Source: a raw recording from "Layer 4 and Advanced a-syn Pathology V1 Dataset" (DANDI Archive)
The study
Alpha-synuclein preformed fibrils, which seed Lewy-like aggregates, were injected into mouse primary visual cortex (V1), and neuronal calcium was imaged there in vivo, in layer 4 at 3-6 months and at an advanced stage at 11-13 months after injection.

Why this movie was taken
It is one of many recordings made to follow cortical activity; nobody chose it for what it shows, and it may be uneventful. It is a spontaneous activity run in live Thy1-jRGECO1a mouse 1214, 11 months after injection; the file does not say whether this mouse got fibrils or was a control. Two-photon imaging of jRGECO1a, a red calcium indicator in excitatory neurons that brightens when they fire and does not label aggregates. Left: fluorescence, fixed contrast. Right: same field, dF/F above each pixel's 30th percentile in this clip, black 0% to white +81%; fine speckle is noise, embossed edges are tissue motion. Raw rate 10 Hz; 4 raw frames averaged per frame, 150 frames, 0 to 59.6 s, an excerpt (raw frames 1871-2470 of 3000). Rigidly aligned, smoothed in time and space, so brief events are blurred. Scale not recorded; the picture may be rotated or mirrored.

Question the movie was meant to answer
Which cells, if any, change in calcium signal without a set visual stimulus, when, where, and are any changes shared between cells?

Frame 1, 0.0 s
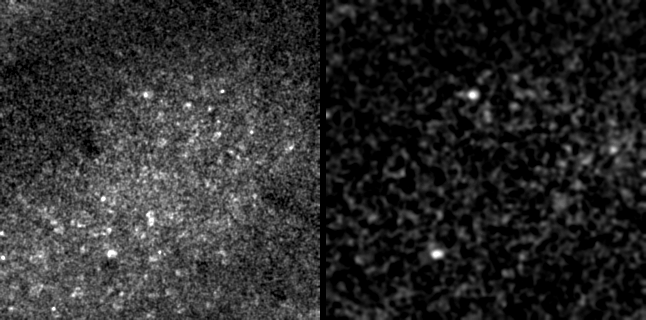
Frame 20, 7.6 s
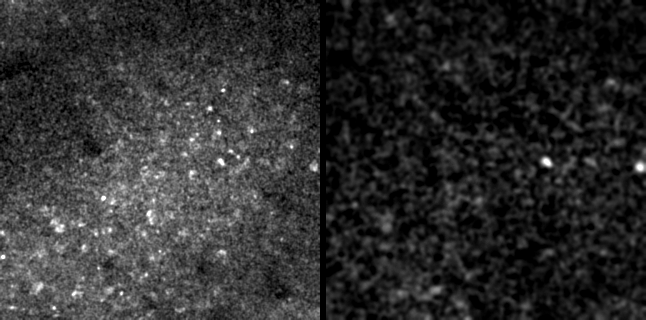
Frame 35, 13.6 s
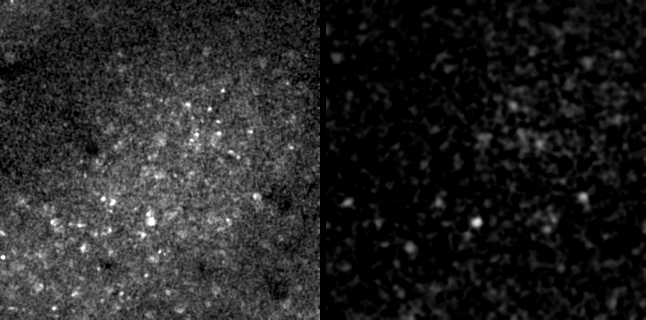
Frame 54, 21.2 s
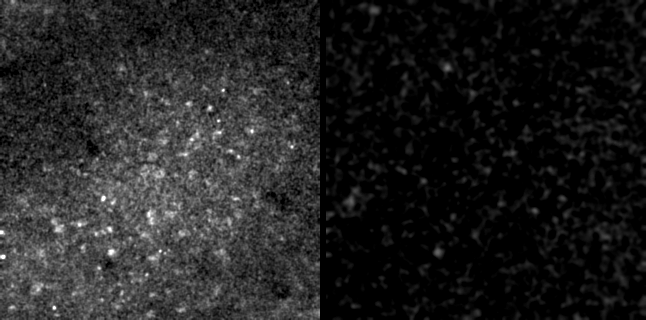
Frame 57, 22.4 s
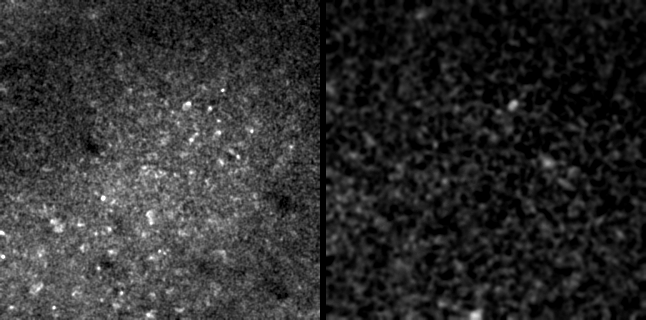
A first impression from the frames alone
The strongest repeat-firing sites seem to sit out the one broad wave. Seen: the central site fires near 13, 47-49 and 52-53 s (perhaps weakly at 42.4 s). The side site fires near 50-51 and 53 s. The lower site fires at 0.0, 37 and 45.6 s, with faint signal at 20.4-21.2 s. None is clearly elevated in the sampled wave frames at 26.0-27.6 s, when about 20 other structures are. Known: cortical neurons differ in how strongly they follow population activity, from 'soloists' to 'choristers'. Inference: wave recruitment may be selective, so the most active cells are not simply the first to respond to shared drive. The sample is one wave and a few sites.

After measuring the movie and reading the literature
Most active sites do not avoid the wave
One broad burst of activity did sweep this patch of mouse visual cortex, and of three repeatedly active spots said to skip it one joined, one was already lit as it began and one stayed quiet, while 13 of the 34 busiest spots joined, no fewer than chance.

Tests that could not be run come first: only one large wave is in this 60 s excerpt, so no cell's repeated response can be measured, and injection status, behaviour and axial motion are unknown. The group counted is bright active sites, not proven neurons.

The wave is real: mean fluorescence peaks at 26.8 s and 54 of 222 sites are active together, against at most about 26 expected from unrelated timings. Lateral shifts are sub-pixel, although they swing by about 0.8 px and image similarity dips at the wave. It still shows as discrete cell bodies.

Of the three sites said to sit it out, two fail to reach threshold and one joins. The side site rises to about 0.4 dF/F at 27.2 s after neuropil correction, some two-thirds of its largest burst. It is often active, so that level is unexceptional for it. The lower site was raised from about 23.6 s, still up at 26.0-26.4 s, then fell as the wave peaked. Only the central site stayed near rest throughout. The lower site is not among the strongest (rank 91 of 196).

The general claim fails. In a site set built without the wave frames, 42 of 138 sites join: 13 of the 34 most active (chance 8.1, p=0.034) and 9 of the 34 least active (chance 2.1). Activity does not predict joining (rho 0.04). Two non-joiners among three is ordinary when most sites do not join. Central and lower bursts also coincide with another population peak. Against this reading, quiet sites gained more relative to chance, and their mean trace peaks slightly higher. Active sites may respond proportionally less; they do not avoid the wave.

Other movies: none of four supports avoidance after controls. In rec_16238564 a looser site set was clearly negative and two bright repeaters dimmed. The field moved about 6 px there, the active group declined beforehand, and the stricter set gives 9/24 against 7.2 by chance. The grating run gives 19/26 against 8.1, possibly stimulus-driven.

Projection and averaging: four-frame averaging and temporal smoothing could hide a brief small response in the central site; left-panel clipping flattens large bursts; the percentile baseline and fixed scale made the side site's rise look modest. The excerpt limits the test to one wave.

Diverse coupling of excitatory cells in mouse V1 is already published (PMC6557841; see also). The record reports nothing on this, and no source paper was found. Nothing new is left. Why the central site stayed quiet is untested.

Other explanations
1. Active cells are soloists that avoid population events (about 4%). For: central site flat; in rec_16238564 the looser ROI set gave 17% versus 34% for most and least active (difference -0.29, CI -0.50 to -0.07), outside its pseudo-wave range on the level measure (-0.14 versus 5th percentile 0.03), and two bright repeaters dimmed through the wave. Against: 13/34 here, 9/24 and 19/26 in the other two, none below chance (p for fewer 0.98, 0.85 and above; 9/24 also when activity is scored in frames 1-70 only). In rec_16238564 the field shifted about 6 px from frame 126, image correlation fell to 0.76, and the active group declined before the wave.
2. Active cells respond, but proportionally less (about 30%). For: gains and mean traces above. Against: could be a ceiling of thresholding and high baseline activity; rec_16238561 goes the other way (19/26; rho 0.38).
3. Display or frame sampling hid the side site's rise (about 60% as a contributor). For: visible but dim in the panel. Against: does not explain the central site.
4. Adaptation of the lower site after recent firing (about 15% for that site). One event; ordinary decay fits too.
5. Motion or focus makes the wave (about 3%). For: residual shift swings about 0.8 px across it, and image correlation dips to 0.78, below the clip's 5th percentile of 0.80. Against: discrete cell bodies and local neuropil subtraction; new activity itself also lowers that correlation.

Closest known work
Nearest opened: PMC6557841 (passages). Mouse V1 two-photon; pyramidal neurons range continuously from weakly coupled soloists to choristers. Same: area, method, idea of diverse coupling. Differs: many cells and subtypes, no fibrils, not one wave. Nothing is left as new here.
PMC7224697 (opened, passages): diverse population coupling in mouse visual cortex calcium data, crediting Okun et al. 2015; links coupling to tuning stability.
PMC13171287 (opened, passages): macaque V1/V4; choristers follow ON-OFF state changes more than soloists, but single cells can switch role in transitions. Spikes, different species.
PMC8643497 (opened, passages): striatal fibrils, mouse S1 two-photon; raised activity and whisking-associated correlation, unchanged stationary correlation. Different area and question.
Okun et al. 2015: tried as PMC4449271, not in the open collection; known only through papers citing it.

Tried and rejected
The first ROI set was detected on all frames, then filtered on out-of-wave activity; because detection and baseline still saw the wave and near-duplicates remained, it was replaced for the main count by a set built without wave frames. In rec_16238564 this change removed the apparent negative (17% versus 34% became 9/24 versus 6/24), so that result depends on the ROI set; the first set remained negative across thresholds and response definitions. In the main movie the level-based difference ranged from -0.14 to -0.05 and the rise-based one from 0.01 to 0.03, all intervals spanning zero. In rec_16238561 results were null in the loose set, positive in stricter sets. Footprint correlation did not discriminate (other-time values span too widely). In a check the ROI printed for the side site lies 10 px away, so that line is not used.
Not run because impossible here: all 3000 raw frames, several waves per cell, injection status, behaviour, z-motion, verified somata.

